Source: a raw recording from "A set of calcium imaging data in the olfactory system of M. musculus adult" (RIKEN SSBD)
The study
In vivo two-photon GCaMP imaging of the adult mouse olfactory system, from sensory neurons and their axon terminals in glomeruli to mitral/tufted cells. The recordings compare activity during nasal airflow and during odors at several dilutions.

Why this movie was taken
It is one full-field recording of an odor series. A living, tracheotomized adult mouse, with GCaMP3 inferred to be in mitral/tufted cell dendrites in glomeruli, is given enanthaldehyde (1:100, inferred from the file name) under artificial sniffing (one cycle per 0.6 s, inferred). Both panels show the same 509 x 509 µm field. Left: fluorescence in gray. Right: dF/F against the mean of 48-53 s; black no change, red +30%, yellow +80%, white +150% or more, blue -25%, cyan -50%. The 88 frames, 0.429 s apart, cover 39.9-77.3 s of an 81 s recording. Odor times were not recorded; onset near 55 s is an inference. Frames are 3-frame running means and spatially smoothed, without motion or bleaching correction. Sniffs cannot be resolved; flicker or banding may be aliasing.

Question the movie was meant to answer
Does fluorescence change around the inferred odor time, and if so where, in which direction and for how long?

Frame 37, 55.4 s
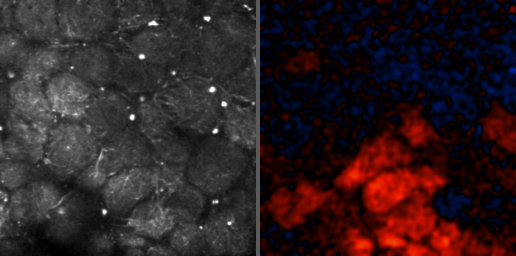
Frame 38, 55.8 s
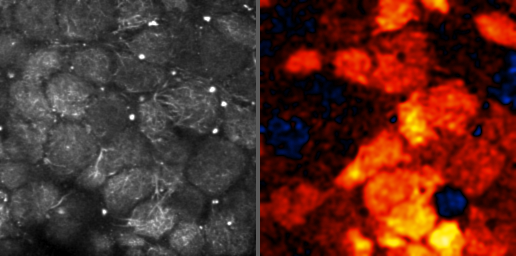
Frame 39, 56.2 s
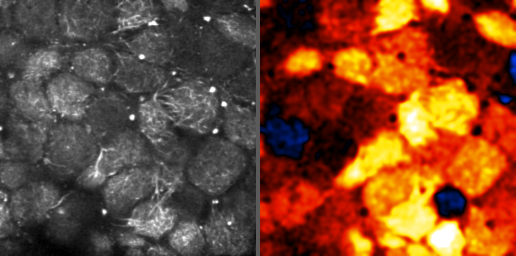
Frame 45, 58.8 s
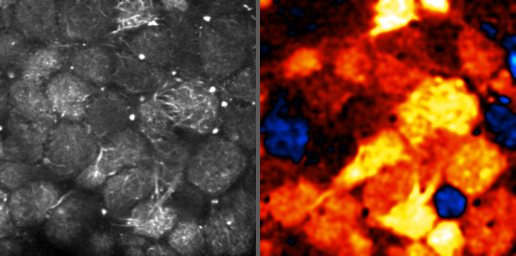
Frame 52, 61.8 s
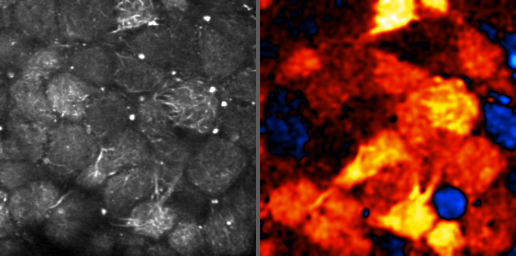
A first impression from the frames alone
An ON-OFF glomerulus: early excitation, decay toward reference during the pulse, then a second sustained activation after the probable odor end. Frames: this territory is among the first to rise at 55.4 s and is strongly raised at 56.7 s. It fades through 60-67 s to near reference at 68.3 s, then refills across its full outline from 69.1 s, is red-orange by 70.9 s and is still raised at 77.3 s. The notes describe the late rise but do not join it to the early response. Inference: one glomerulus signals both onset and offset. Candidates are release from presynaptic or periglomerular inhibition, sensory neurons disinhibited as concentration falls, or post-inhibitory rebound. The notes report that the late rise repeats in two other recordings.

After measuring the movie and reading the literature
One smell-map unit answers odor start and end
In an adult mouse's olfactory bulb, one glomerulus (a knot of nerve endings) lit up when an odor probably began, faded to its resting level, then lit up again for at least 8 seconds after the odor probably ended, in 3 of 3 recordings of the same field and odor.

What cannot be tested comes first. Odor times were not recorded, pulse length did not vary, and there is no air-only or sensory-axon movie. That the second phase is tied to odor removal is therefore inferred, and its cause is untested.

What is seen is solid. In this field of mitral/tufted dendrites, the rounded glomerulus beside the coarse-stranded one responds twice in 3 of 3 recordings. It rises with the earliest glomeruli at 55.4 s, peaks at +88%, fades to +12% by 66-67.4 s, reaches its resting level at 68.2 s, then climbs to +42% at 71.2 s. The other two recordings give second peaks of +60% and +53%. The re-rise is 26 to 36 times the resting noise. It is not unique: 3 of 13 ON-responding territories sampled re-rise by more than 15%, counting a weaker left one and one cut by the frame edge; 10 do not.

Artefacts fail. The image moves by at most 0.4 pixel. The coarse neighbour regains only 3-13% from its lowest frame, the dark gap does not brighten, and the signal stops at the glomerulus edge. Frame averaging blurs timing but cannot make a second rise lasting 9 s. The percentages depend on an unknown display offset; the dip and second rise do not.

Several glomeruli collapse together near 67.7-68.3 s, the best marker of odor end. The second rise follows by about 1.5 s in 3 of 3. I take an OFF response as most likely, about 85%. A fixed delay from onset, or a response to the valve or airflow, is not excluded, and the dip in movie 2 did not shift with its other events. Fine patterns of the two phases agree (r 0.70-0.76 within recording), but both also resemble the resting image, so identical cells are not proven.

Release from inhibition, or rebound, fits a hexagonal neighbour that is suppressed in odor and rises after it. Recovery of strongly adapted sensory neurons fits as well.

OFF responses in the bulb are known. PMC3578271 reports juxtaglomerular OFF cells, one shown following pulse duration, and OFF in 2% of responding glomerular regions. The nearest paper, PMC13066794, reports persistent OFF activity in mouse mitral/tufted glomeruli, nearly mutually exclusive with ON. What remains is one clear glomerulus with both, a partial exception that the word 'nearly' allows; one of my two population measures agrees with that paper. The source paper was not found. I score this as a clean, repeated new case of a known kind, in one field with one odor and presumably one animal.

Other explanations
1. Light scatter or out-of-focus signal from the coarse neighbour: contradicted (about 2%); its own re-rise is +0.03 to +0.13 and the gap stays dark.
2. Motion, focus, bleaching or display: contradicted (<2%); small shifts, 3 of 3 repeats, neighbours move in opposite directions, seen in raw frames and in the separate dF/F panel.
3. Second phase at a fixed delay from onset: not excluded, about 7%; only its nearness to the synchronous collapse speaks against it.
4. Response to airflow, pressure or carrier change at valve closing: not excluded, about 6%; no air-only record.
5. Sensory neurons strongly adapted or blocked at 1:100, firing again at a lower concentration: a mechanism inside the OFF reading, about 40%. The decay in odor and 1.5 s lag fit; untested.
6. Overlapping dendrites of another glomerulus, or a different cell group in the OFF phase: not excluded, about 5% for overlap; similar fine patterns argue against it.

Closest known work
Nearest: PMC13066794 (opened in passages): two-photon GCaMP6f of mouse M/T glomerular dendrites, 5-s odors; OFF responses persist, ON and OFF ensembles are 'nearly mutually exclusive' and anticorrelated; rebound excitation after suppression is mentioned. Same: M/T glomerular OFF activity lasting seconds. Left as new: ON and OFF excitation together in one glomerulus. 'Nearly' leaves room for it, and that paper's heat maps may contain such glomeruli; I could not see them. My coarse ON and OFF block maps correlate at +0.20 to +0.28, but ON against post-minus-pre change is -0.63 to -0.71, in line with that paper.
PMC3578271 (opened in passages): juxtaglomerular imaging; 3% of responding cells and 2% of 91 responding glomerular regions had OFF signals at 9% saturated vapor; an OFF cell's latency followed pulse duration, the test missing here. Mixed cells; passages read give each one type.
PMC8059884 (opened in passages): diverse glutamate dynamics onto M/T dendrites; no second excitation in passages read.
PMC7335155, PMC7073388, PMC8127944 (opened in passages): no ON-OFF glomerulus in passages read; PMC8127944 cites rebound in tufted cells. PMC11908152 (searched for offset terms): no match. PMC4585128 (title and opening only): habituation after 30-s odor attributed to reduced peripheral input.

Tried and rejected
Scatter, drift, repeated frames and saturation as causes. Using recording-to-recording shifts to separate delay from onset and from offset: shifts are only 0.3-0.5 s, pulse length is constant and one dip did not shift, so it fails. A general inverted afterimage: sign depends on the measure. A claim of uniqueness: dropped, since 3 of 13 ON territories re-rise. Pixel classification gave two main regions, this one with its linked process and the right-edge one, but its noise estimate was uneven (0.07, 0.21, 0.07), so ROI traces carry the claim.
Processing: the 3-frame mean cannot create a dip and a 9-s second rise, but blurs times by about 0.4 s and could shallow the dip. Smoothing cannot spread light across the dark gap. dF/F size depends on unknown display offset: shifting it by -5 to +8 units changes ON from +0.67 to +1.69 and OFF from +0.30 to +0.75, but the dip stays at -0.02 to -0.05. The excerpt stops at 77.3 s, so the end of the second phase is unseen.

